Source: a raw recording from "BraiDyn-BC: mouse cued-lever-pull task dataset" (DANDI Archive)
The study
25 water-restricted, head-fixed mice were trained over 15 sessions to pull a lever with the right forelimb after a tone for water, while the dorsal cortex was imaged through the intact skull. The same mice were also imaged at rest and, under anaesthesia, during sensory stimulation. The collection asks how cortex-wide activity relates to movement and to changes in behaviour during learning.

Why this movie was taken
It is an awake resting recording made after the task on training day 7, with the animal no longer thirsty; no tones or rewards, lever free to pull. Female VGluT1-Cre::Ai162 mouse, 117 days old; GCaMP6s in excitatory neurons reports population activity, not single cells. Left panel: blue-excited fluorescence, fixed contrast. Right panel: blue minus violet dF/F (blood-flow correction; some vessel signal remains), relative to each pixel's 25th percentile in the clip, black -4.3% to white +26.8%. Olfactory bulbs at top, visual cortex at bottom, left hemisphere on the left. 199 frames, 0-59.4 s, about 0.3 s each (9 raw frames averaged, so faster events are blurred); an excerpt not chosen for its content. Lever pulls: 16.6-16.8, 18.2-18.4, 20.0, 41.7-42.2, 43.4-43.9, 45.3 s; licks 41.8-41.9 s. Load-sensor body movement was raised about 16-22 and 42-46 s, near 0.7-1.0 otherwise. Spatial scale not recorded.

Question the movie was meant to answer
How does activity vary across the dorsal cortex in an awake, untasked mouse, and does it differ between quiet periods and spontaneous movement?

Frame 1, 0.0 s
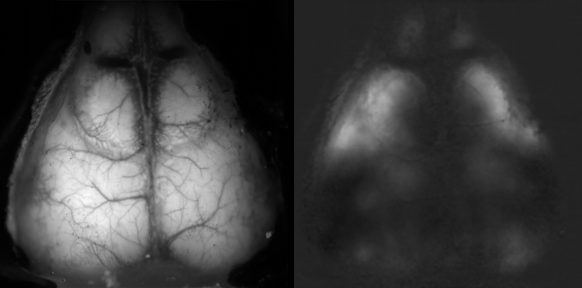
The excitatory neurons of the dorsal cortex carry GCaMP6s, which brightens as calcium enters active cells, so each patch reports the summed activity of many cell bodies, dendrites and axons, probably weighted toward the upper layers. Frontal motor areas lie behind the olfactory bulbs, somatosensory areas behind and lateral to them, retrosplenial cortex along the posterior midline and visual cortex at the back. These areas are linked by thalamic loops, long-range cortical axons and the corpus callosum, so matching areas in the two hemispheres often rise together. In other awake mice, arousal and spontaneous movements, including of the face and whiskers, drive much of this activity. The recording asks whether quiet rest and self-initiated movement produce different patterns here, without cue, reward or thirst.

At the start the cortex is already regionally active although body movement is low and no pull or lick is registered. Anterolateral frontal cortex is strongly raised in both hemispheres, extending back into lateral sensorimotor cortex, probably including mouth and face territory. Medial frontal and retrosplenial cortex stay near baseline, with only faint patches in parietal and posterior, probably visual, cortex. Small face movements missed by the sensors could explain this, as could internally generated activity; one frame cannot separate them. The slow decay of GCaMP6s may also preserve activity from just before the clip.

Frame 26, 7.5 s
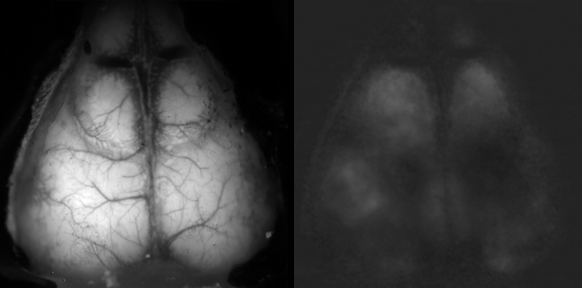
The excitatory networks cycle through different regional patterns while the body is still, so low movement here does not mean a uniformly quiet cortex. The opening anterolateral frontal activity falls steeply by 1.2 s and, apart from a weak flicker near 2 s, is almost gone by 1.5 s, a drop compatible with firing subsiding and GCaMP6s releasing its calcium. As it fades, limb and trunk, whisker and visual cortex are weakly raised on both sides until about 2 s. Frontal cortex then acts in short bilateral pulses: one at 3.6 s that is over by 4.2 s, a weaker one at 5.1 s, and a stronger one at 7.2 s that is already dimming at 7.5 s. This latest pattern reaches nearer the midline than the first, so it probably recruits more medial secondary motor cortex.

Central sensorimotor cortex dips on both sides from about 2.4 to 5 s, deepest on the right at 4.5 s. About a third of that right-sided dip comes from a rising violet reference, so reduced firing and imperfect blood-flow correction probably both contribute. Such paired changes fit shared callosal or thalamic drive, but the hemispheres are not locked together: visual cortex is raised mainly on the right around 4-6 s, and at 7.5 s a left posterolateral patch, probably whisker somatosensory cortex, has no equally strong partner. Unmeasured whisker movement or internal fluctuation could explain this.

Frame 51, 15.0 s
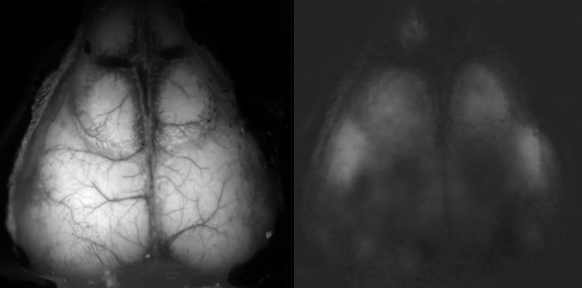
The cortex switches between two nearly opposite regional patterns while the body is still registered as quiet. Anterolateral frontal cortex falls first, to about 4% below its baseline on both sides at 10.5-10.8 s. Medial frontal and retrosplenial cortex then rise along the midline at 11.1-11.4 s, together with posterolateral, probably whisker, somatosensory cortex in both hemispheres. The frontal dip is equally deep in the uncorrected fluorescence, so reduced firing explains it better than the blood correction. By 13.8 s the pattern has reversed: anterolateral frontal and adjoining lateral sensorimotor cortex are strongly active on both sides and retrosplenial cortex is low again. By 15.0 s the frontal part has roughly halved, leaving activity concentrated farther back in lateral, probably mouth and face, somatosensory cortex.

That late order could suggest orofacial motor output followed by sensory feedback. However, lateral cortex also led the episode, rising from 12.3 s, about a second before the steep frontal rise at 13.5 s, so a simple output-then-feedback sequence does not fit. Shared or overlapping orofacial drive is as likely, and there is no face video. The pattern precedes the 16.6 s pull, yet the clip opened with a similar one without a pull, so it is not specific to pulling.

The left olfactory bulb also rises from 8.7 s, peaks around 11.4-12.6 s and then weakens, possibly reflecting sniffing or odour input to mitral and tufted cells.

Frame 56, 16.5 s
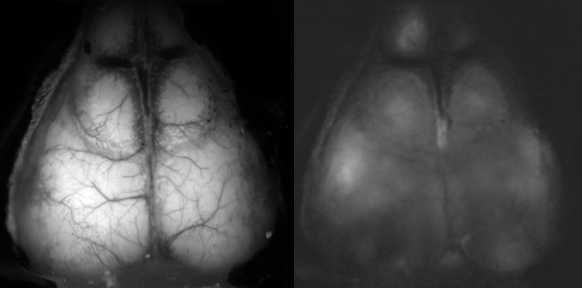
The cortex passes from a regional pattern to a broad rise as the body starts to move. The left lateral activity spreads backward into probable whisker somatosensory cortex at 15.6 s, just before body load rises near 16 s. Its right counterpart stays narrow and then fades. One-sided input from the right whiskers or face could explain this, though no face video confirms it.

Between 16.2 and 16.5 s, central sensorimotor and parietal cortex rise in both hemispheres while anterolateral frontal cortex changes little. A posterior patch, probably right visual cortex, has also been growing since about 15.9 s. Such breadth fits arousal and movement-related input in other awake mice better than a command confined to left forelimb cortex. Averaging may blend the 16.6 s pull into this frame, so preparation and feedback cannot be separated. The left olfactory bulb strengthens again, possibly with sniffing.

The abrupt midline streak follows the venous sinus, so it probably reflects brain shift or blood, not firing; motion may also contribute to the broad rise.

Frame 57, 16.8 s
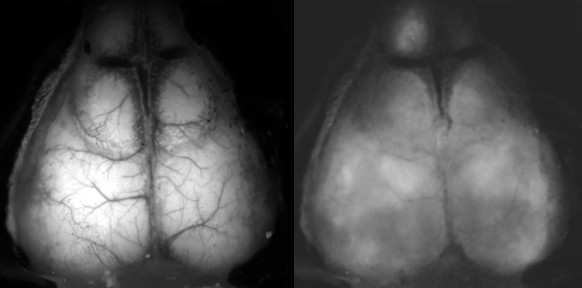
The excitatory networks now rise together across most of the dorsal cortex as the mouse pulls the lever and its body moves. The strongest new activity is a pair of medial patches behind motor cortex, probably hindlimb and trunk somatosensory cortex with some forelimb territory. Touch and proprioceptive feedback from a whole-body adjustment would explain why both sides respond to a right-forelimb pull, though motor copies and arousal could add to it.

Lateral somatosensory cortex and posterolateral, probably visual, cortex also rise on both sides, so the earlier left bias lessens. Medial frontal cortex joins more moderately, while anterolateral frontal cortex does not join on either side, unlike in the quiet-period frontal episodes.

A rise of about 10% within 0.3 s, while the violet reference moves by 2% or less, suits near-synchronous calcium entry better than slower blood flow. Its regional edges, including a sharp posterior border on the left, and the fading midline streak make motion a weaker explanation for the whole rise, without excluding some contribution.

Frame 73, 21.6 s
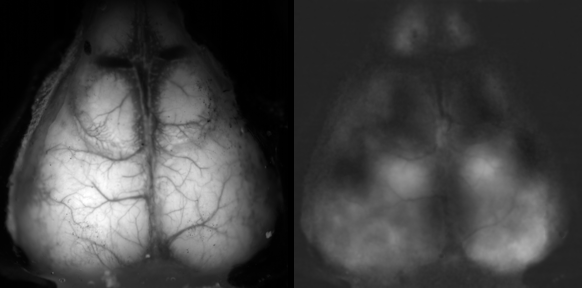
The excitatory networks narrow from the brief cortex-wide rise into a sustained posterior pattern that follows the whole movement bout more than single pulls. Frontal cortex is already falling by 17.7 s, while the paired medial patches, probably hindlimb and trunk somatosensory cortex, and posterolateral, probably visual, cortex climb to a peak around the second pull at 18.3 s. They stay raised past 20 s, also in the uncorrected fluorescence, too long for GCaMP6s decay from one burst, so continuing postural feedback and arousal probably sustain them. Blood flows into the active limb cortex meanwhile, lowering the violet reference by about 8%. The third pull adds no clear cortex-wide surge.

Meanwhile the corrected signal in anterolateral frontal cortex sinks 1-2% below baseline on both sides, deepest near 20 s, and lateral, probably mouth and face, somatosensory cortex falls toward baseline. Orofacial drive has probably ended. The frontal undershoot itself is weak evidence for inhibition: the uncorrected fluorescence stays near or slightly above baseline while the violet reference rises, as a local loss of blood or motion could produce.

By 21.6 s the posterior activity has dropped sharply as the bout ends, leaving weaker limb patches and right-biased visual activity; anterolateral frontal cortex begins to recover. The right olfactory bulb, active from 18.3 s, fades with the left, possibly reflecting changing sniffing.

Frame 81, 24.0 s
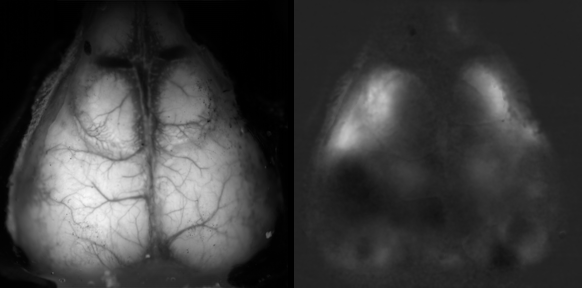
With the movement bout over, the excitatory networks swing back to the anterolateral frontal pattern of the earlier quiet periods. Visual and neighbouring posterior cortex lose most of their remaining activity between 21.9 and 22.5 s, while the paired limb and trunk patches fade more gradually and are barely visible by 24.0 s. Limb cortex does outlast visual cortex, but only briefly: its uncorrected fluorescence reaches baseline at about 23.1 s, some 0.6 s after visual cortex, perhaps during postural settling. The faint limb signal after that comes from blood that is still raised there, so it should not be read as continued firing.

Anterolateral frontal cortex stays weakly raised until 22.8 s, then climbs steeply in both hemispheres. On the left it spreads back into lateral, probably mouth and face, cortex, while the somatosensory cortex just behind falls below baseline, in the uncorrected fluorescence as well. Unrecorded orofacial movement or internally generated drive could produce this. The next pull is over 17 s away, which further weakens pull preparation as the explanation. Both olfactory bulbs fade, possibly as sniffing subsides.

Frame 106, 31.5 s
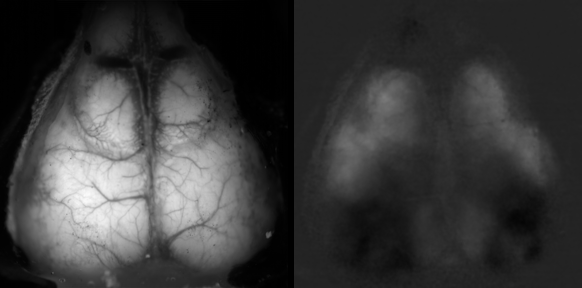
While the body stays quiet, the excitatory networks hold the anterolateral frontal pattern and then break it with two abrupt bursts in visual cortex. Frontal and lateral cortex stay strongly raised on both sides to 26.7 s while visual cortex builds slightly. At 27.0 s visual cortex jumps within one averaged step, to about 15% on the left and 22% on the right, nearly as strong as in the movement bout, and frontal cortex drops by about half. The burst fades steeply, and right visual cortex is below baseline by 28.2 s. A second burst of about 11% on both sides peaks at 29.4 s, this time alongside strong frontal activity, and is gone by 30.0 s. Visual cortex is therefore not tied to registered movement, nor always opposed to frontal cortex. The violet reference hardly moves at the 27.0 s jump, which points to calcium entry. Gaze shifts could contribute, since saccade-responsive cells occur across mouse visual areas [PMC10506534], as could arousal or internal drive; no eye video can decide.

Between the bursts, frontal activity narrows to paired, more medial foci, probably secondary motor cortex, with separate lateral, probably mouth or whisker, foci. All of it collapses at 30.0 s as the second burst ends, then returns as a strong frontal-to-lateral surge that peaks at 30.9 s and is dimmer by 31.5 s. Visual cortex dips below baseline during this surge, probably through reduced firing with some delayed blood inflow, while retrosplenial cortex rises faintly.

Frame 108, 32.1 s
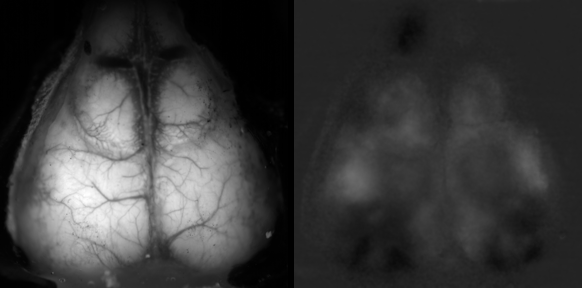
The excitatory networks leave the frontal-to-lateral pattern abruptly while the body stays quiet. The bilateral band holds through 31.8 s, then by 32.1 s anterolateral frontal cortex has lost most of its signal on both sides. Activity remains in paired lateral foci, probably mouth or whisker somatosensory cortex, more compact on the left. This repeats the frontal-first fading of 13.8-15.0 s, so frontal activity may tend to end before its lateral partner, although lateral cortex has also led, so this need not mean motor output followed by feedback.

At the same step, central sensorimotor and parietal cortex rise modestly from their dip, and a faint band appears in posteromedial frontal cortex, so activity redistributes rather than simply stopping. The frontal loss, within one 0.3 s step, is about as fast as GCaMP6s allows; mean half-decay times of about 0.4-0.65 s were measured in neurons of other GCaMP6s mice [PMC4177405]. Firing therefore probably ceased abruptly. The violet reference barely changes, so blood-correction error does not explain the drop. Visual cortex stays low. The left olfactory bulb falls progressively below baseline without a matching right-sided dip, possibly reflecting reduced sniff-driven input or local blood signal.

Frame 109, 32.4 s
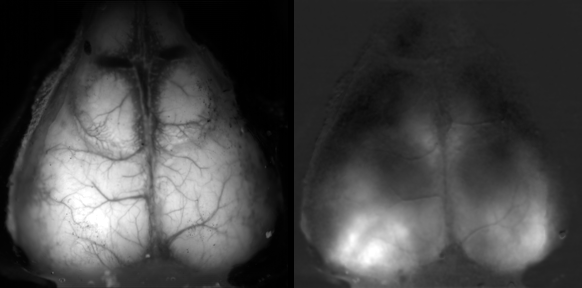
The excitatory networks flip within one averaged step from a weak lateral pattern to a powerful visual-cortex burst, although body movement stays low and no pull occurs. Posterior, probably primary and higher visual, cortex jumps from just below baseline to about 22% on the left and 14% on the right. The left rises in several separate foci, while the right is strongest laterally. This is the third such burst of this quiet period, after 27.0 and 29.4 s, but the first to be stronger on the left. A gaze shift, eye opening or sudden arousal could drive it, as could rebound after the earlier silence; without eye video none can be chosen.

Medial frontal and retrosplenial cortex are also raised along the midline, retrosplenial most, while anterolateral frontal cortex sinks below baseline, echoing the opposition at 11.4 s. A posterior-dominant state therefore does not require registered body movement. The left lateral focus dims as activity moves behind it.

The speed and patchiness favour calcium entry, and the violet reference moves by only about 2%, so blood flow can explain little of the jump; newly visible vessel outlines may still reflect slight motion or blood.

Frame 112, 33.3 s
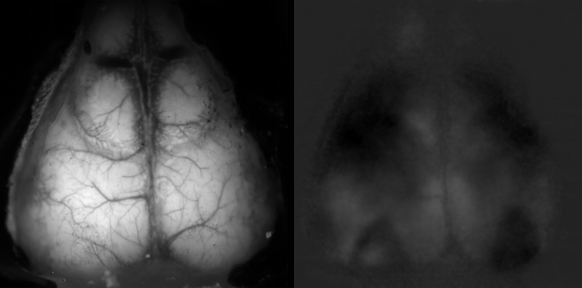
The visual-cortex burst proves short-lived: excitatory firing probably stops soon after 32.4 s, and the network settles into a weak midline pattern while the body remains quiet. The burst dims by about a quarter by 32.7 s, then drops steeply by 33.0 s. By 33.3 s a sharply bounded patch of right visual cortex lies below baseline, whereas the left keeps a small focus, perhaps part of primary visual cortex, inside a dim arc. GCaMP6s clearance can explain the fall but not the undershoot, which suggests suppressed firing or imperfectly corrected blood inflow; the violet reference does fall by 2-3% here, showing that blood arrives as the burst ends. The bursts at 27.0 and 29.4 s were also followed by dips, at least on the right, so an aftermath of either kind looks repeatable.

Retrosplenial and adjoining medial parietal cortex fade less and now stand out faintly on both sides, perhaps held up by continuing thalamic or association input. Anterolateral frontal and lateral sensorimotor cortex sink further, so they do not rebound as visual activity ends. The left olfactory bulb recovers from its dip, possibly with renewed sniffing.

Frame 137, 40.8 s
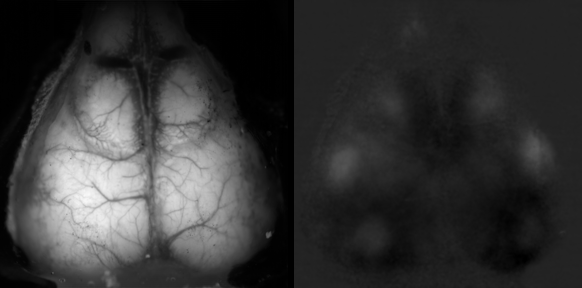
The excitatory networks alternate visual silence with two more abrupt visual bursts while the body is quiet. After the 32.4 s burst, the undershoot spreads to both hemispheres, reaches the bottom of the display range around 34.2-34.8 s and lasts on the right to 35.7 s. The violet reference is lowest near 33.3-33.6 s and back above baseline by 35.1 s, whereas the uncorrected visual signal stays low, so blood inflow explains only the start of the dip and reduced firing probably sustains it. A small left focus, probably whisker somatosensory cortex, stands out within the dip at 34.5 s, so the silence is not cortex-wide.

Visual cortex then bursts on both sides at 36.0-36.6 s, to 12-13%, and again at 39.0 s, to about 13% at its peak, followed by a dip of about 2-4% by 40.2 s. With 27.0, 29.4 and 32.4 s, this makes five bursts spaced 2.4-3.9 s apart without registered movement. Repeated gaze shifts, fluctuating arousal or a slow internal cycle could pace them. The left olfactory bulb brightens during 36-38 and 39-40 s, possibly with sniffing.

Frontal cortex rises weakly at 37.5-38.1 s and again by 39.3 s; lateral, probably mouth or whisker, somatosensory cortex peaks just after, at 39.6 s. This order would fit motor output followed by feedback, but the reverse order near 12-13 s shows it is not fixed. At 40.8 s paired lateral and frontal foci stand out while medial frontal cortex is low. The next pull is 0.9 s away, but similar quiet-period patterns make preparation only one possibility.

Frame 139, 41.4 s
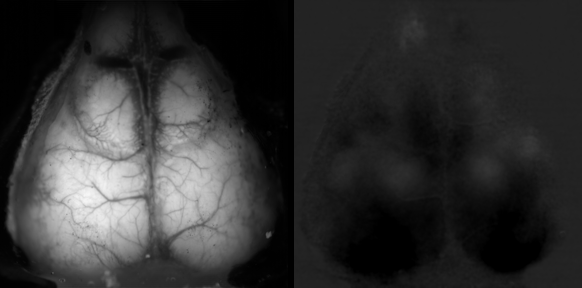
The excitatory networks swap their lateral and frontal activity for paired limb and trunk foci just before the second movement bout. Lateral, probably mouth or whisker, somatosensory cortex dims between 40.8 and 41.4 s, first on the left, and anterolateral frontal cortex loses its weak rise. By 41.4 s medial foci appear on both sides, matching the probable hindlimb and trunk cortex of the 16-20 s bout, though far weaker: they rise by only about 1%, and stand out partly because the cortex around them has sunk. The pull registers at 41.7 s and body load rises near 42 s, so early postural shifts below sensor threshold could be feeding back, or motor preparation could contribute; averaging limits the timing. No comparable foci preceded the first bout.

Visual cortex instead sinks well below baseline on both sides, right first and then left, whose small focus disappears. This contrasts with its rise at the earlier movement onset. It had already dipped once after the 39.0 s burst and partly recovered, so this may be the same aftermath renewed. The violet reference is close to its baseline and the uncorrected fluorescence is equally low, so reduced firing fits better than blood-correction error. The left olfactory bulb rises slightly, possibly with sniffing.

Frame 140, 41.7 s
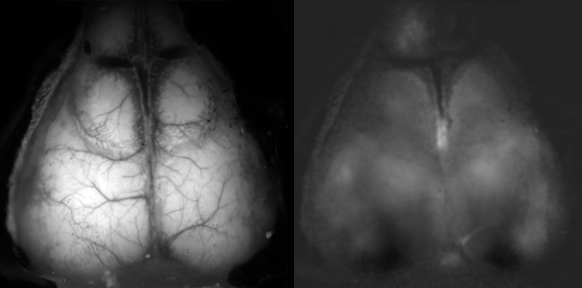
The excitatory networks rise together across most of the dorsal cortex as the second movement bout begins, repeating the broad recruitment of the first. The limb and trunk foci that appeared faintly at 41.4 s strengthen in place on both sides, so they probably marked the start of this response, either as early postural feedback or as motor drive. Lateral, probably whisker or mouth, somatosensory cortex joins on both sides, with a distinct left focus, while medial frontal cortex rises more moderately. The pull begins at 41.7 s and licking at about 41.8 s, so averaging may blend preparation with the first sensory feedback.

Visual cortex is only partly recruited: its lateral margins rise, but posterior cores remain below baseline on both sides. Arousal alone would therefore have to act unevenly, perhaps against continuing suppression or residual blood signal. The bright sinus streak and a posterior vein edge point to brain shift, which may inflate the broad rise but less easily explains the paired foci. The left olfactory bulb stays active, possibly with sniffing.

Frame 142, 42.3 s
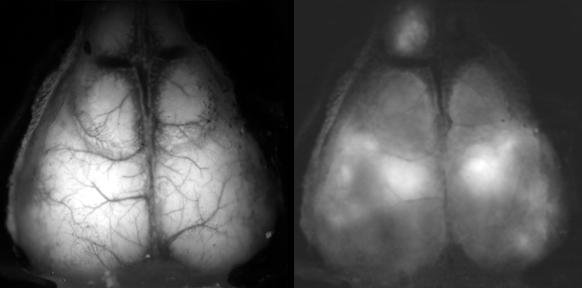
The excitatory networks turn the broad onset response into a strong, bilateral somatosensory pattern during the pull and body movement. The paired foci, probably hindlimb and trunk cortex with some forelimb territory, climb steeply by 42.0 s and further by 42.3 s, just after the pull ends. Continuing postural and limb feedback could sustain the drive, although slow GCaMP6s summation also delays the peak. More anterolateral patches join on both sides, probably forelimb or mouth cortex; the brief licking may contribute.

Frontal cortex rises only moderately, so this pattern again looks more sensory than a focal motor command, without excluding motor copies or arousal. Visual cortex climbs out of its dip but stays comparatively weak, especially on the left, while a right posterolateral focus strengthens. The sinus streak disappears by 42.3 s as the foci keep growing, which weakens motion as their explanation. The left olfactory bulb also rises sharply without its right partner, possibly reflecting sniffing or uneven odour input.

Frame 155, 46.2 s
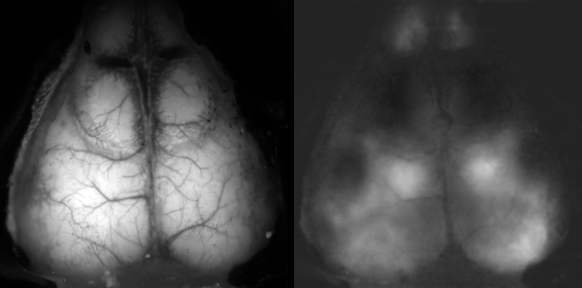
The excitatory networks settle into the same sustained posterior state as in the first movement bout, so this pattern now looks like a repeatable companion of whole-body movement. The broad response first subsides at 42.9 s, when frontal cortex drops and the paired limb and trunk foci dim. Those foci strengthen again at 43.5 s, during the second pull, and stay high through 45.6 s; the third pull adds little. Renewed postural and limb feedback probably sustains them. The sinus streak returns with the second pull, but the foci outlast it, so motion alone cannot explain them.

Visual cortex joins late, climbing to a peak on both sides by 44.1 s and strongest on the right. Arousal or gaze shifts could provide this slower drive. Meanwhile lateral, probably mouth or face, somatosensory cortex declines toward baseline, probably as orofacial drive ends. Anterolateral frontal cortex falls to baseline or up to 1% below it, but its uncorrected fluorescence stays near or slightly above baseline while the violet reference rises, as in the first bout, so this is weak evidence for inhibition.

By 46.2 s the limb foci are fading as the bout ends. The right olfactory bulb has become active while the left weakens, possibly reflecting altered sniffing.

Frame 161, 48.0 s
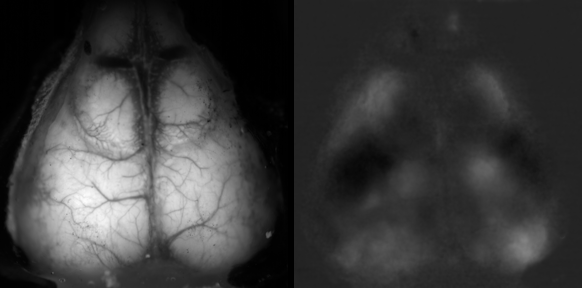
The excitatory networks hand over from the movement-bout pattern to the quiet anterolateral frontal one, as they did after the first bout. The paired limb and trunk foci keep declining smoothly, the left nearly gone by 48.0 s while the right persists. That pace suits postural drive tapering off plus slow GCaMP6s clearance, although about half of the last right-sided signal reflects blood that is still raised there.

Visual cortex fades alongside them rather than dropping first, as it did near 22 s, and stays right-biased. Its early loss is therefore not a fixed part of a bout's end. Retrosplenial and medial parietal cortex have returned near baseline by about 48 s.

Anterolateral frontal cortex emerges from its dip on both sides and climbs from 47.4 s, overlapping the posterior remnants. Just behind it, lateral somatosensory cortex sinks about 3% below baseline, deepest on the left. Local inhibition or lost sensory drive could explain this, since the uncorrected fluorescence also falls. Delayed blood inflow does not fit, because the violet reference is raised rather than lowered there; that raised reference deepens the dip.

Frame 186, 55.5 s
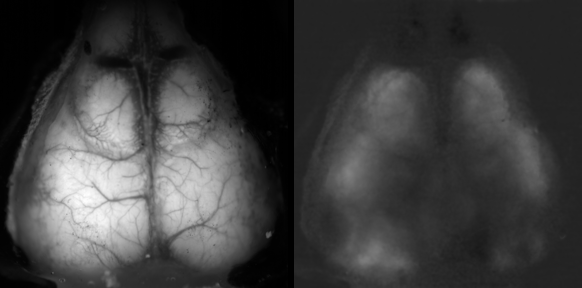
The excitatory networks finish leaving the movement-bout state and build an alternating frontal-to-lateral pattern, with the body registered as quiet. The lateral somatosensory dip has largely filled by 49.2 s. From 49.8 s small paired foci appear in frontal, lateral and probable limb and trunk cortex. The limb foci are sharper than at 49.2 s, so the smooth decline described at 48.0 s was not the end of limb activity; small postural adjustments or internal drive could have renewed it.

Anterolateral frontal and lateral, probably mouth or face, cortex rise steeply on both sides from 50.7 s and stay active through 54.3 s, too long for GCaMP6s decay from one burst. Within this episode they take turns: frontal cortex peaks at 51.3, near 53 and 54.3 s, and its dimming at 52.2 s leaves compact lateral foci at their strongest. Repeated, unrecorded orofacial movements probably contribute. Both regions weaken by 54.9-55.2 s, and at 55.5 s the lateral foci brighten again while frontal cortex is only moderate; the limb foci are gone.

Visual bias switches from right to left, peaking near 54 s, so its drive is not shared equally. The left olfactory bulb's rise at 49.2-50.7 s subsides, possibly with sniffing, while the right bulb settles below baseline.

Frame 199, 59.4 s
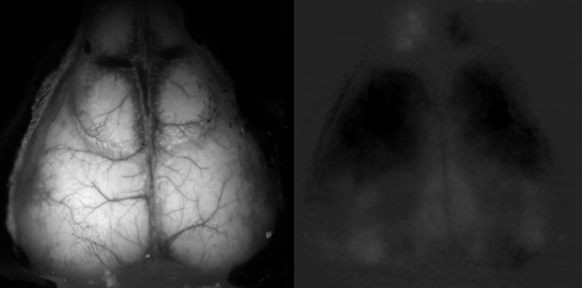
The excitatory networks carry the frontal-to-lateral pattern through another few seconds of quiet, then collapse it into one of the deepest frontal dips of the clip. At 56.1 s it tightens into paired lateral, probably mouth or whisker, foci and more medial frontal foci, then spreads into a broad band by 57.6 s. At 58.2 s lateral cortex dims while anterolateral frontal cortex holds, so the frontal-first fading proposed as a recurring sequence is not fixed.

By 58.8 s frontal activity has mostly gone and visual cortex jumps to about 10% on the left and 7% on the right, without registered movement. This resembles the step from frontal activity to the visual burst at 32.1-32.4 s, though it is weaker. It largely fades by 59.4 s, as frontal and lateral sensorimotor cortex sink far below baseline and retrosplenial cortex stands out faintly. Frontal firing probably stopped abruptly: the uncorrected fluorescence falls as steeply, while the violet reference stays nearly level, so newly arriving blood does not explain the dip. The left olfactory bulb rises alone, possibly with sniffing. Quiet rest thus ends as changeable as it began.

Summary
The dorsal cortex behaves as a set of linked excitatory networks. Thalamic input and callosal and long-range cortical axons probably coordinate them, and GCaMP6s reports their summed calcium. During registered quiet, anterolateral frontal and lateral, probably mouth and face, cortex repeatedly became active on both sides (0, 13.8, 24-27, 28-32, 51-58 s). These episodes alternated with midline or posterior states, and were joined or replaced by abrupt bilateral visual-cortex bursts at 27.0, 29.4, 32.4, 36.3 and 39.0 s, with a weaker one at 58.8 s. Bursts reached 11-22% and were usually followed by a dip.

Both movement bouts, from about 16 and 42 s, began with broad cortical recruitment (16.8, 41.7-42.3 s). Activity then concentrated in paired medial foci, probably hindlimb and trunk somatosensory cortex, joined by visual cortex, while anterolateral frontal cortex fell to baseline or slightly below. The foci lasted through each bout, so postural feedback and arousal probably sustained them more than single pulls did. After each bout, the frontal pattern returned within a few seconds (24.0, 48.0 s). The clip ended with a deep frontal and lateral dip (59.4 s).

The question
The movie answers partly. Activity varies strongly by region, usually with rough bilateral symmetry, and quiet is not inactive: compare the frontal pattern at 0.0 s, the visual bursts at 27.0 and 32.4 s and the frontal dip at 59.4 s. Movement differs mainly in its breadth and in strong, sustained limb and trunk activity (16.8-21.6, 41.7-46.2 s); 42.3 s shows this best. Visual activation and frontal dips also occur at rest, so they do not distinguish movement. The frontal dips at rest (10.8, 59.4 s) are real falls in fluorescence, whereas the shallow ones during movement appear mainly after the blood correction. Another resting mouse of the same line, with no pulls, also showed repeated abrupt visual bursts.

Only two bouts in one mouse are available. Missing face, eye and whisker video means "quiet" may include small movements. Averaging, slow GCaMP6s, brain shift and residual blood signal prevent separating motor command, feedback and arousal.

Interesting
Paired limb and trunk foci appear faintly at 41.4 s, before the pull registers at 41.7 s. Postural adjustment may precede the pull, or the cortex may prepare it. They rise only about 1%, were not seen before the first bout, and similarly sharp foci appear at 50.1 s without a pull, so the link to the pull is tentative. Full-rate frames aligned to many pulls, with limb video or muscle recordings, could separate these.

The five visual bursts between 27 and 39 s come 2.4-3.9 s apart. Their jumps are calcium-like, because the violet reference barely moves. After 32.4 s blood inflow peaks about a second later, but the dip outlasts it, so reduced firing probably contributes; I am fairly sure of the sequence and less sure of its cause. Gaze shifts are one candidate driver. Eye tracking, electrode recordings and GCaMP-free controls would test it. Dips are relative to each pixel's 25th percentile, so they alone do not show inhibition.

The olfactory bulbs often differ: the left is active almost alone at 42.3 and 59.4 s. Uneven nasal airflow or odour input could explain this. The right bulb is dimmer, so its displayed changes are damped more, but the difference at these times is also present in the uncorrected fluorescence. Sniffing is a guess. Airflow sensors at each nostril, with one blocked in turn, would test it.

